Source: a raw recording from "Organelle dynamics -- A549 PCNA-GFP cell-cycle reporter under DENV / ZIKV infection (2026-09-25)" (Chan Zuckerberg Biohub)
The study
Live A549 human lung adenocarcinoma cells, endogenously tagged with PCNA-GFP, are filmed uninfected or infected with Dengue or Zika virus at MOI 5, on a microscope combining label-free and light-sheet imaging. The collection, 33 fields per condition, records cell-cycle reporter signal and label-free cell structure over the course of infection.

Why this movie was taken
It is one of the Zika virus fields (MOI 5, well C4), not chosen for what it shows; it may be uneventful. Left panel: fluorescence, white = PCNA-GFP, a reporter of DNA replication foci in S phase. Right panel: label-free phase of the same field, one plane. 91 frames, 30 min apart, from 3 h to 48 h after infection; 0.227 µm per pixel. Virus was added before filming began. No channel reports which cells are infected. The fluorescence is a projection that may not span the whole cell depth, reduced in size and shown at gamma 0.55 with fixed contrast, so the brightest parts can saturate. Bleaching, drift and focus are uncorrected. Fields of one well may overlap.

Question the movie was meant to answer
Do PCNA signal and its pattern, and cell shape, number and division, change between 3 and 48 h after Zika virus is added, and if so, how and when?

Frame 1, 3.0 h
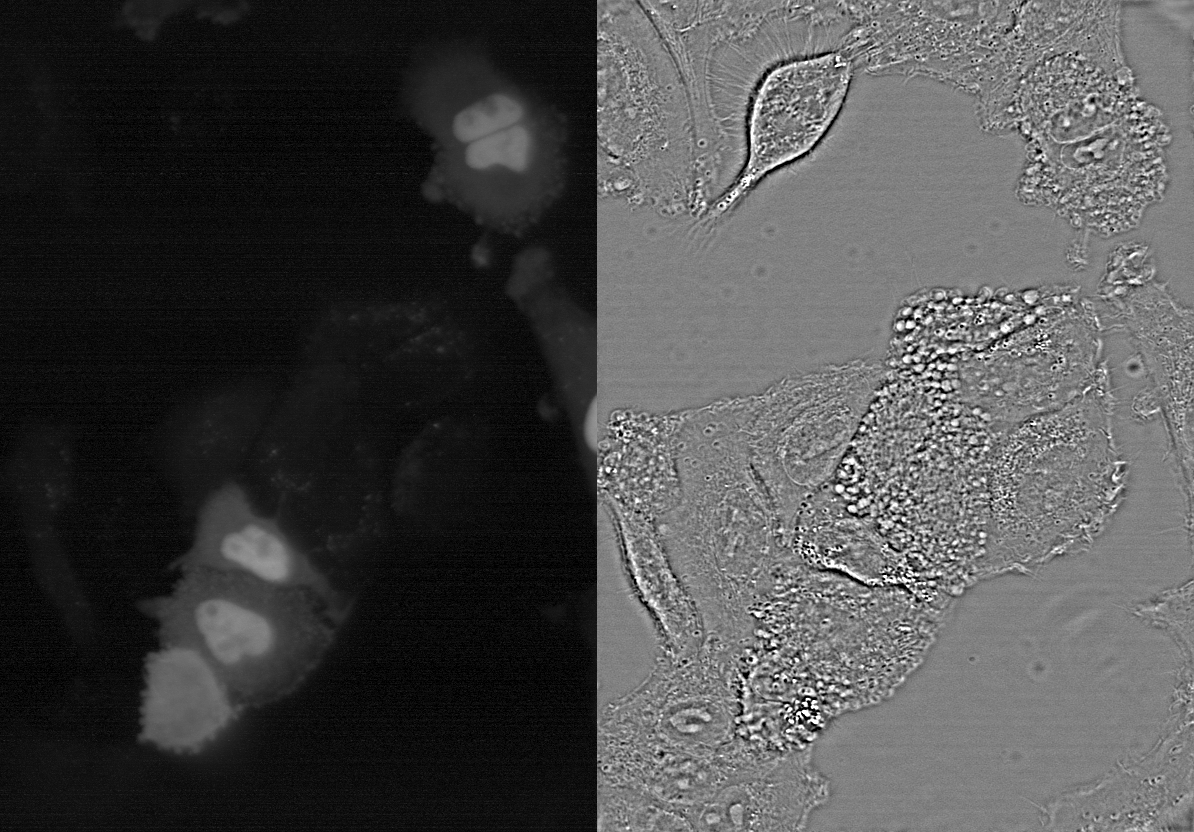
These are A549 lung carcinoma cells, an adherent epithelial line that spreads, crawls and divides roughly once a day in culture. PCNA is the sliding clamp that holds DNA polymerase on its template. In other work it is diffuse in the nucleus in G1 and G2, gathers into replication foci in S phase, and disperses through the cell when the nuclear envelope breaks down in mitosis. Zika enters by endocytosis and copies its RNA on remodelled ER; the movie asks whether that course disturbs replication, division or cell shape.

At 3 h, only a minority of cells carry clear PCNA-GFP, so the reporter speaks for few of them; faint puncta in the others are probably autofluorescent vesicles. The interphase nuclei hold smooth, rather weak PCNA with dark nucleoli, which fits G1 best; uninfected fields show brighter nuclei with obvious S-phase foci at this time. One compact body at the cluster's edge has PCNA throughout and no nuclear outline, yet lies flat with ruffled edges, so it is probably just leaving mitosis. Two closely apposed nuclei elsewhere are separated by a cell boundary, so they are probably recent daughters.

Most cells are flat and attached, and a spindle-shaped one trails retraction fibres. Dense refractile droplets already pack one cluster, probably too early to be a viral effect, so they form the baseline.

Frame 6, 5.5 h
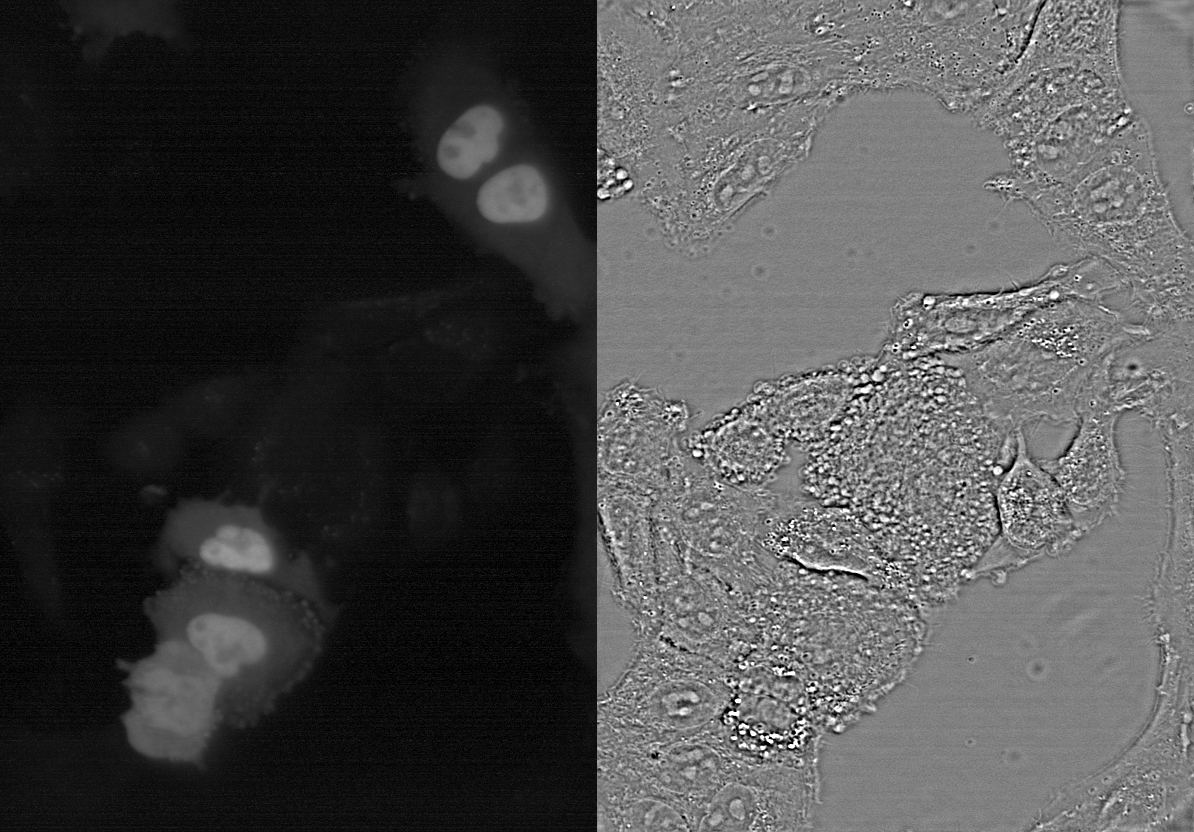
Mitosis is still running normally: four cells divide within 2.5 h. Two flat cells beside the droplet-rich cluster round up by 4.0 h and are cleaving or divided by 4.5 to 5.0 h. A third on its far side contracts at 4.5 h, is spherical at 5.0 h and is replaced by two spreading daughters at 5.5 h. Rounding to daughters takes about an hour, so these cells were probably already in late G2 and Zika has not blocked their mitotic entry or exit. The faint PCNA-GFP fills the whole sphere, as expected once the nuclear envelope has broken down.

The fourth is the spindle-shaped cell, which had become two cells by 3.5 h, so its fibres were mitotic retraction fibres rather than a migrating tail. The compact PCNA-filled body is finishing a mitosis of its own. A seam crosses it by 4.5 h, and by 5.0 h PCNA is about 1.6 times stronger in a lobe beside the seam than in the cytoplasm, with nuclear outlines following at 5.5 h. Nuclear envelopes have probably reformed, but import is slow to restore the normal contrast.

The paired nuclei move apart, their centres going from about 8 to 15 µm, as two new daughters would. No nucleus shows clear S-phase foci.

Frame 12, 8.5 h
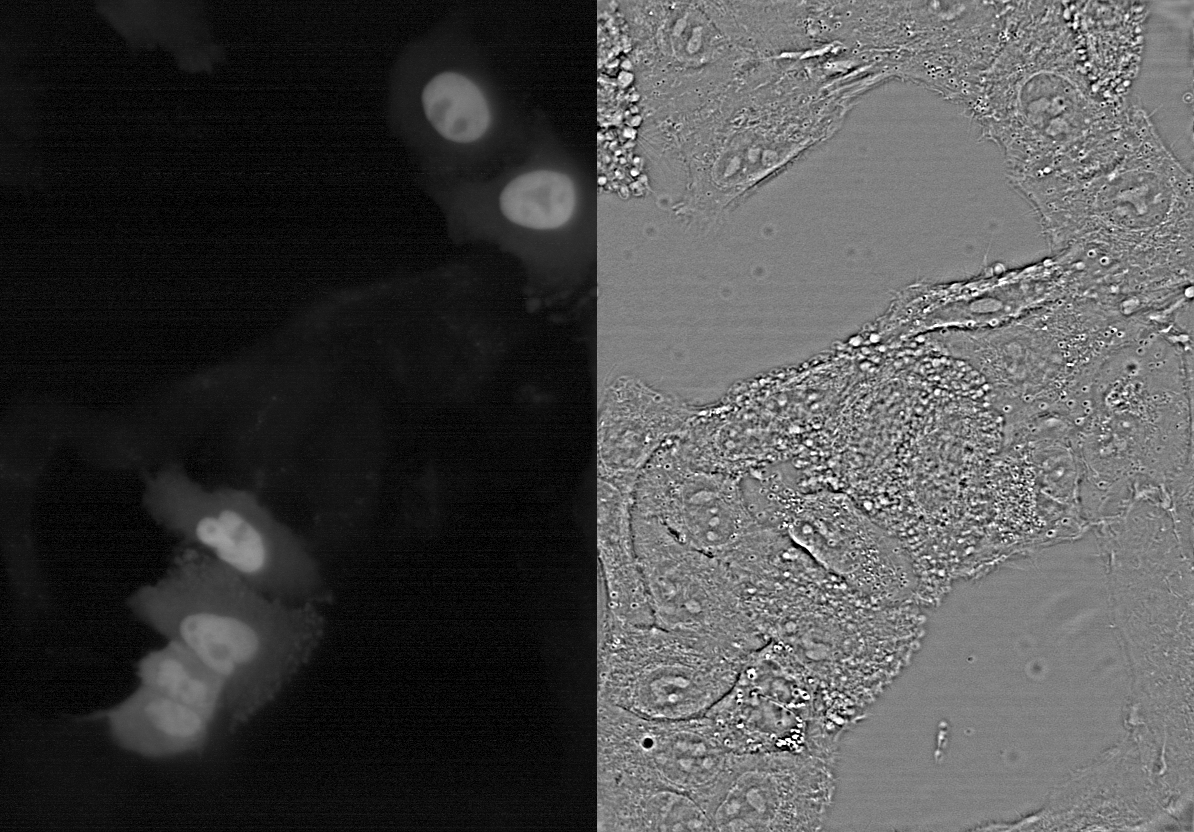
The compact cell has divided, and its two daughters are rebuilding their nuclei. Nuclear PCNA keeps rising above the cytoplasm, reaching roughly twice its level by 8.5 h with dark nucleoli visible, as resumed import after envelope reformation would give. A thin continuous boundary runs between the two nuclei in the label-free view from about 6 h, matched by a dark line in PCNA-GFP, so cytokinesis most simply succeeded and the nuclei belong to two tightly apposed sisters. What is unusual is the pace: PCNA has taken more than five hours to concentrate. Nothing ties that delay to Zika.

The other pair of nuclei have roughly doubled their separation to about 28 µm and their cytoplasms part, as independent daughters. The topmost labelled cell of the compact cell's group has an increasingly lobed nucleus, but no nucleus shows clear replication foci.

The daughters beside the droplet-rich cluster flatten and close the gap there. Two further cells round near the field's edges, at 6.0 and 8.0 h; vesicle-packed cells follow at both sites and stay attached, favouring division over death, though daughters are not resolved.

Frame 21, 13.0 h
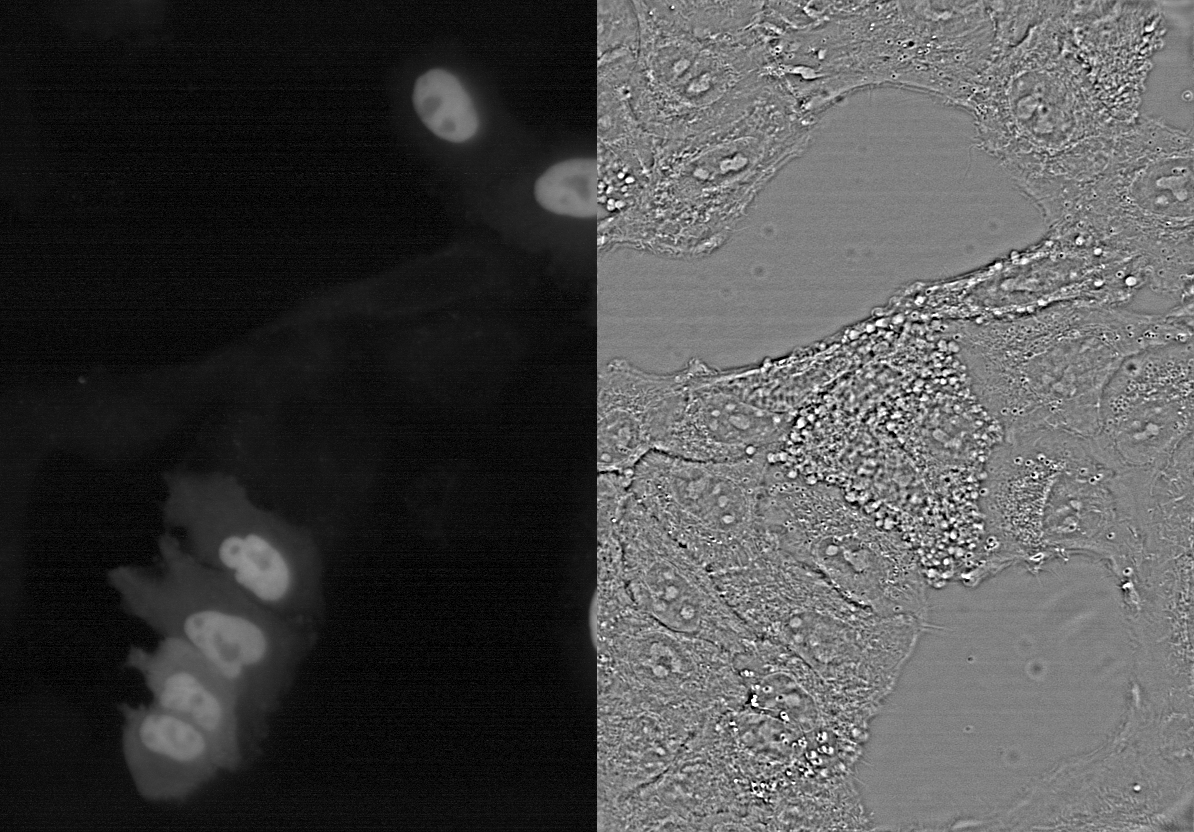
Division continues through 13 h, so Zika has not visibly stopped these cells from entering or leaving mitosis. In the droplet-rich mass two neighbours divide together. Both are flat at 9.5 h, both are spheres filled with faint PCNA-GFP at 10.0 h, and by 10.5 h several compact, droplet-rimmed bodies are re-spreading there. Each sphere is about 16 to 17 µm across, as large as other whole mitotic cells here, its own retraction fibres anchor it, and a plate-like band crosses the lower one. These are therefore two parent cells near metaphase rather than the two halves of one. The droplets, now coarse and densely packed, survive the divisions. Another cell rounds at the lower edge at 11.0 h and is flat by 11.5 h, probably having divided, though I cannot identify its daughters.

The formerly compact cell's two daughters spread with their nuclei side by side on either side of a thin boundary. The upper pair keep separating, as independent cells would. Their cytoplasmic PCNA fades, perhaps through thinning or continued import, with bleaching possible. No PCNA-positive nucleus shows clear replication foci, and the topmost cell's lobed nucleus stays intact. I see no clear cytopathic change.

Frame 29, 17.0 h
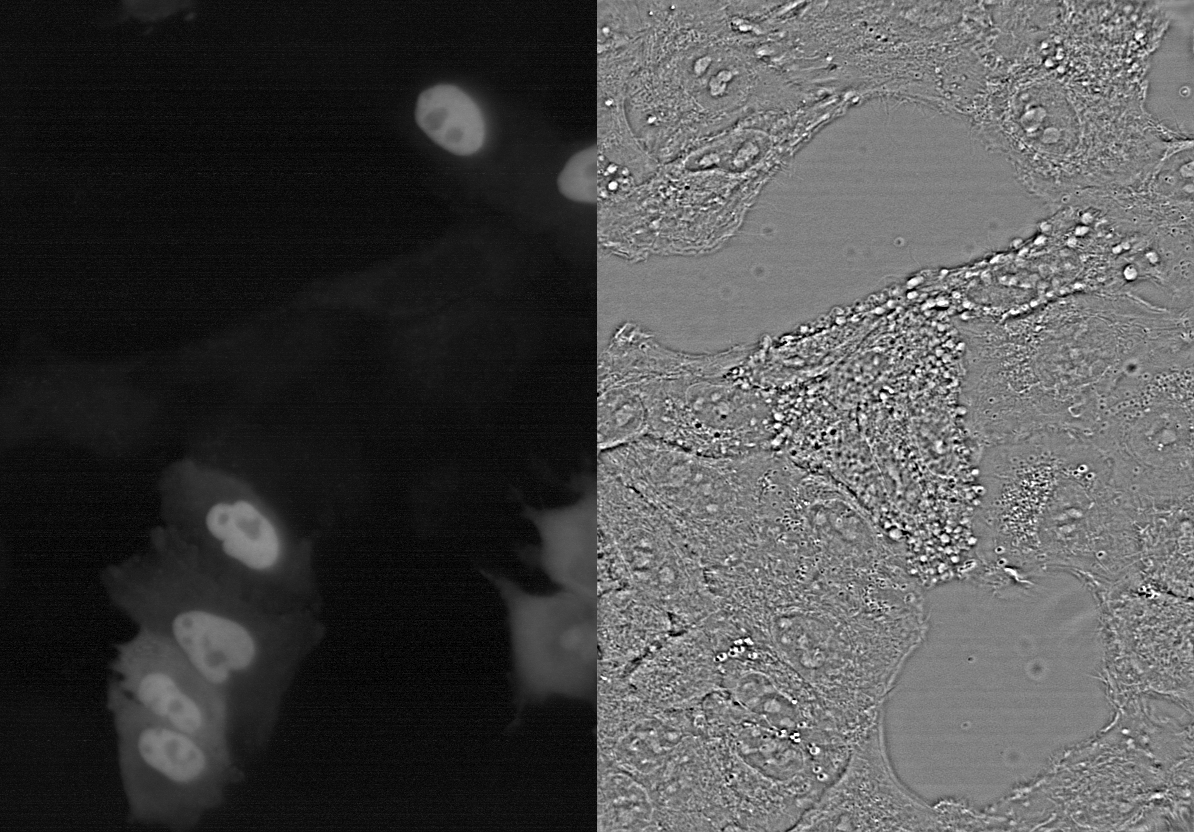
Mitosis is still completing at 17 h, now in a cell with strong PCNA-GFP. At the field's edge, PCNA fills a rounded cell at 15.5 and 16.5 h, as expected after nuclear envelope breakdown. By 17.0 h two spiky, spreading cells lie there, almost certainly its daughters. PCNA is still mostly cytoplasmic, with a small brighter patch in the lower daughter that is probably a nucleus beginning re-import. The labelled nucleus seen there at 13.0 h may be the parent's.

Two other cells are round at 16.5 h and flat by 17.0 h: one among the cells below the droplet-rich one, the other beside the lower gap, anchored by retraction fibres. Both probably divided, though I cannot assign daughters. The lower gap has shrunk by about a third since 13 h, to roughly 1,700 µm², as cells, perhaps including daughters, spread into it.

The compact cell's two daughters drift slightly apart and stay divided by a thin boundary, which supports completed cytokinesis. A boundary also separates nuclei inside the droplet-rich mass, as expected of several daughters. The topmost cell's lobed nucleus is intact, and no labelled nucleus shows clear S-phase foci. I see no convincing cytopathic change.

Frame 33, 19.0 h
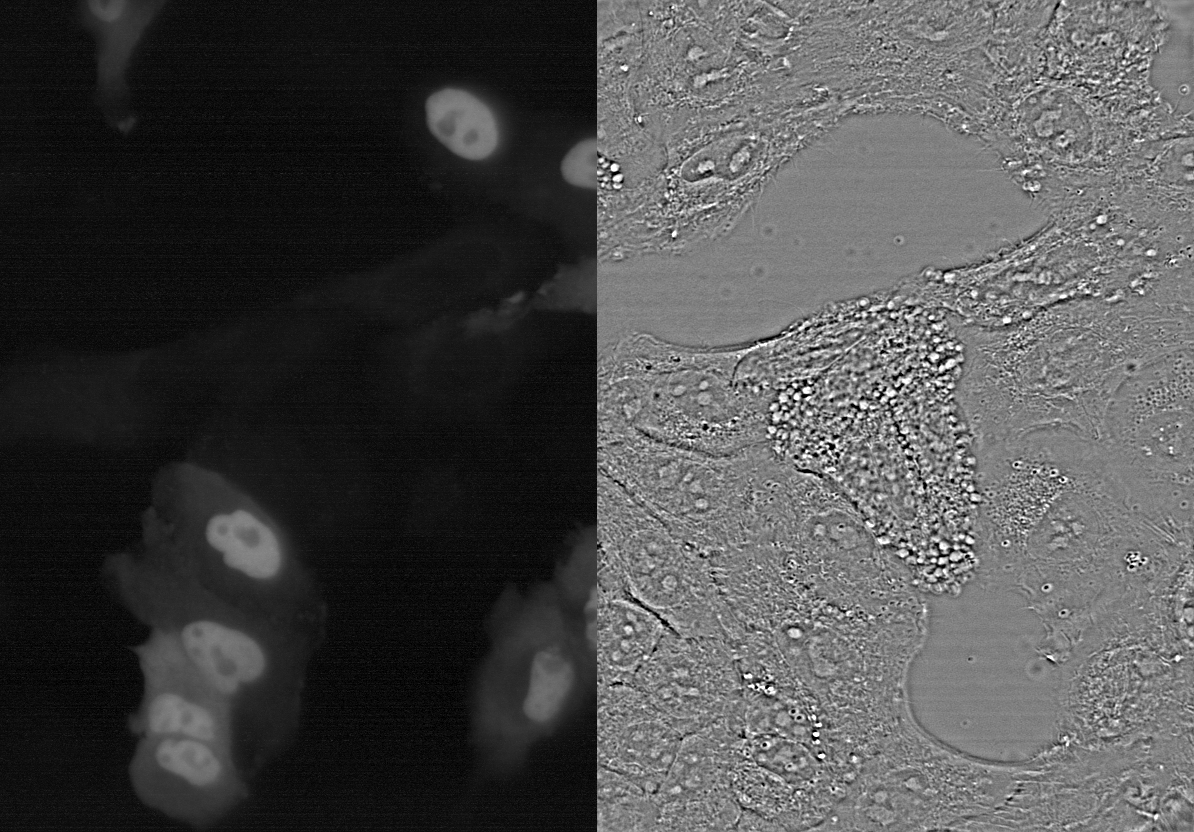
The two labelled daughters at the field's edge are returning to interphase, so this division reached nuclear reassembly at 17 to 19 h. By 17.5 h PCNA marks a nucleus in each, still patchy in the lower one, and by 19.0 h that nucleus stands well above its cytoplasm. This fits resumed nuclear import after envelope reformation; the mottling probably reflects chromatin and nucleoli still reorganising. Nuclear contrast returns within 30 min here, so the hours taken by the compact cell's daughters were not typical. The lower daughter loses its spikes and spreads into the lower gap, which halves in area in 2 h, while its sister crawls out of view.

Labelled cells also extend processes in from the top and right edges, so migration, not new PCNA expression, adds signal here. The compact cell's two daughters press close again, with the boundary between them still present.

Droplets in the dense mass look coarser and more refractile, through fusion, cell thickening or focus change. I see no new mitotic rounding, clear replication foci or obvious cell death.

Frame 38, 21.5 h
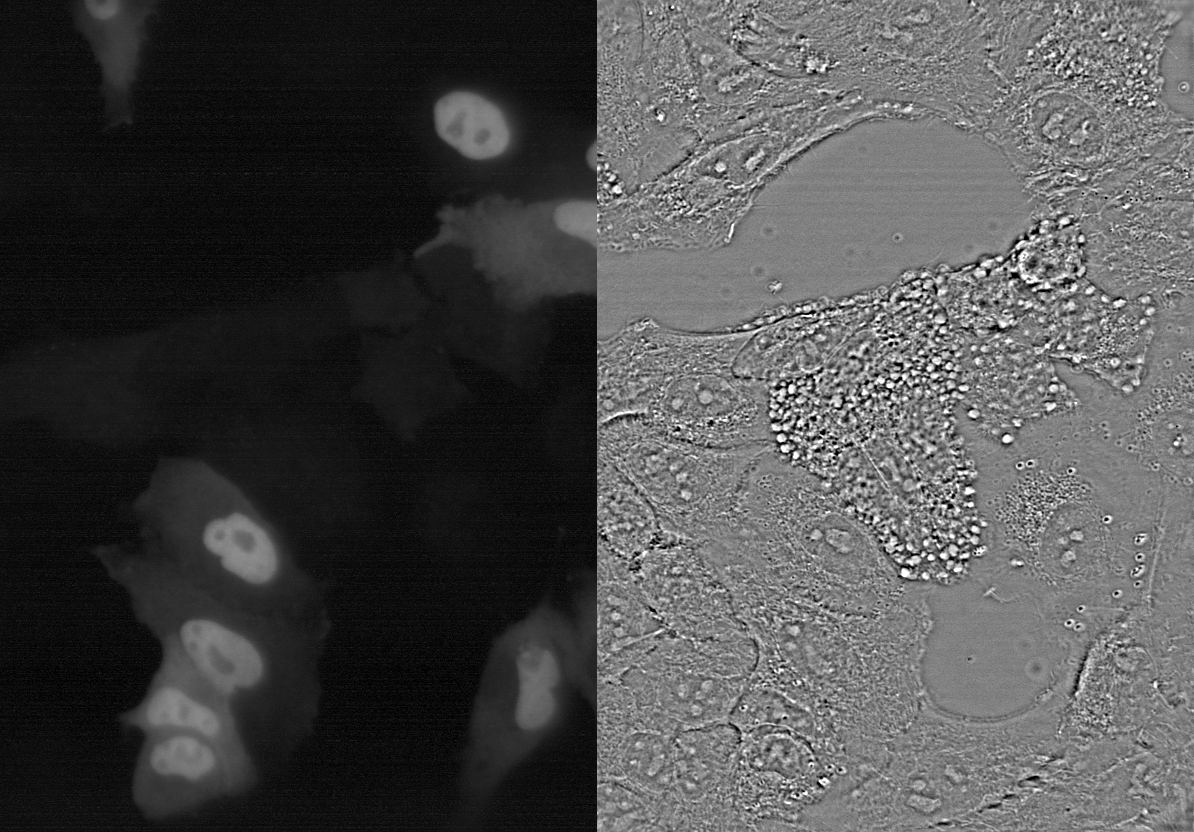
Three cells divide in quick succession, so mitosis still runs at normal speed about 21 h after Zika was added. Between the droplet-rich mass and the upper gap, the first is a sphere filled with faint PCNA-GFP at 20.0 h, two touching daughters at 20.5 h and re-spreading by 21.0 h. The elongated cell above it is still flat at 20.5 h, round at 21.0 h and probably two daughters by 21.5 h, one of them still compact. At the left edge a third cell contracts at 20.5 h and gives two smaller bodies divided by a boundary at 21.0 h.

The daughters by the gap spread with refractile droplets along their margins, although their parents looked much sparser when flat. Rounding probably concentrates existing vesicles, so coarse droplets alone are weak evidence of infection; the dense mass has kept its droplets since its own rounding at 10 h, so it may differ.

A labelled cell advances from the right edge with ruffled protrusions, bringing its nucleus into view. The lower daughter from the edge division elongates, keeping PCNA enriched in its nucleus. The lower of the compact cell's two daughters gains a sharp outline around a granular zone beside its nucleus, its boundary with its sister now plain. I see no clear S-phase foci or cell death.

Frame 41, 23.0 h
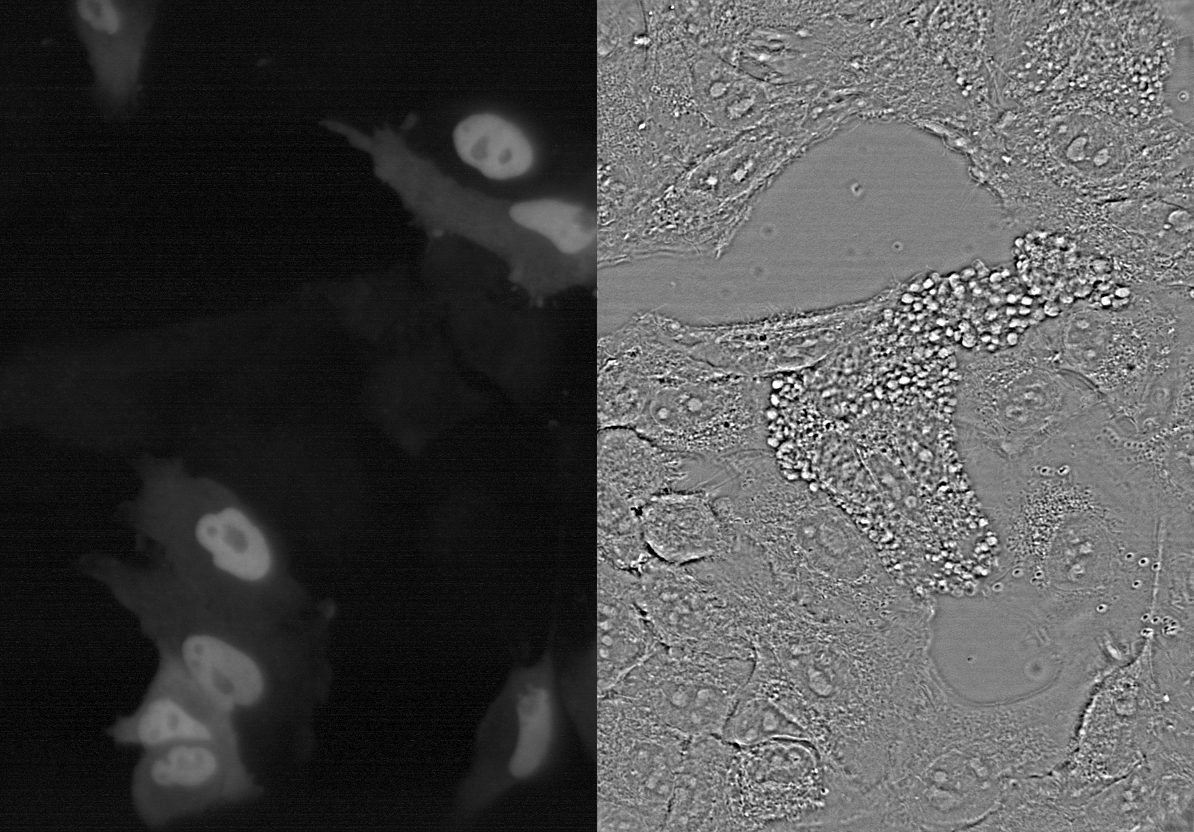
Mitosis continues 22 to 23 h after Zika was added. Two more cells, one above the upper gap and one at the left edge, round with radiating retraction fibres at 22.5 h. By 23.0 h the upper one has re-spread, closing the space its rounding opened; a compact cell and a spreading neighbour at the left are probably daughters.

The first 20.5 h daughters have flattened, exposing nuclei and losing most coarse marginal droplets. This supports temporary crowding of vesicles by rounding. Droplets instead pack a band along the gap, probably in the later-dividing pair.

The labelled cell entering from the right extends competing protrusions at 22.0 h, then withdraws the lower one and elongates along the gap margin, its nucleus following. This is directed crawling, probably driven by actin at the winning front.

The compact cell's two daughters press against a bright curved boundary. The upper one's nucleus grows angular, while the lower one's is flattened against that boundary by a granular zone beside it. Zika gathers ER into a perinuclear replication compartment in other work [PMC10754076], so a viral factory is possible, though crowding by the neighbour could do the same. I see no clear S-phase foci or cell death.

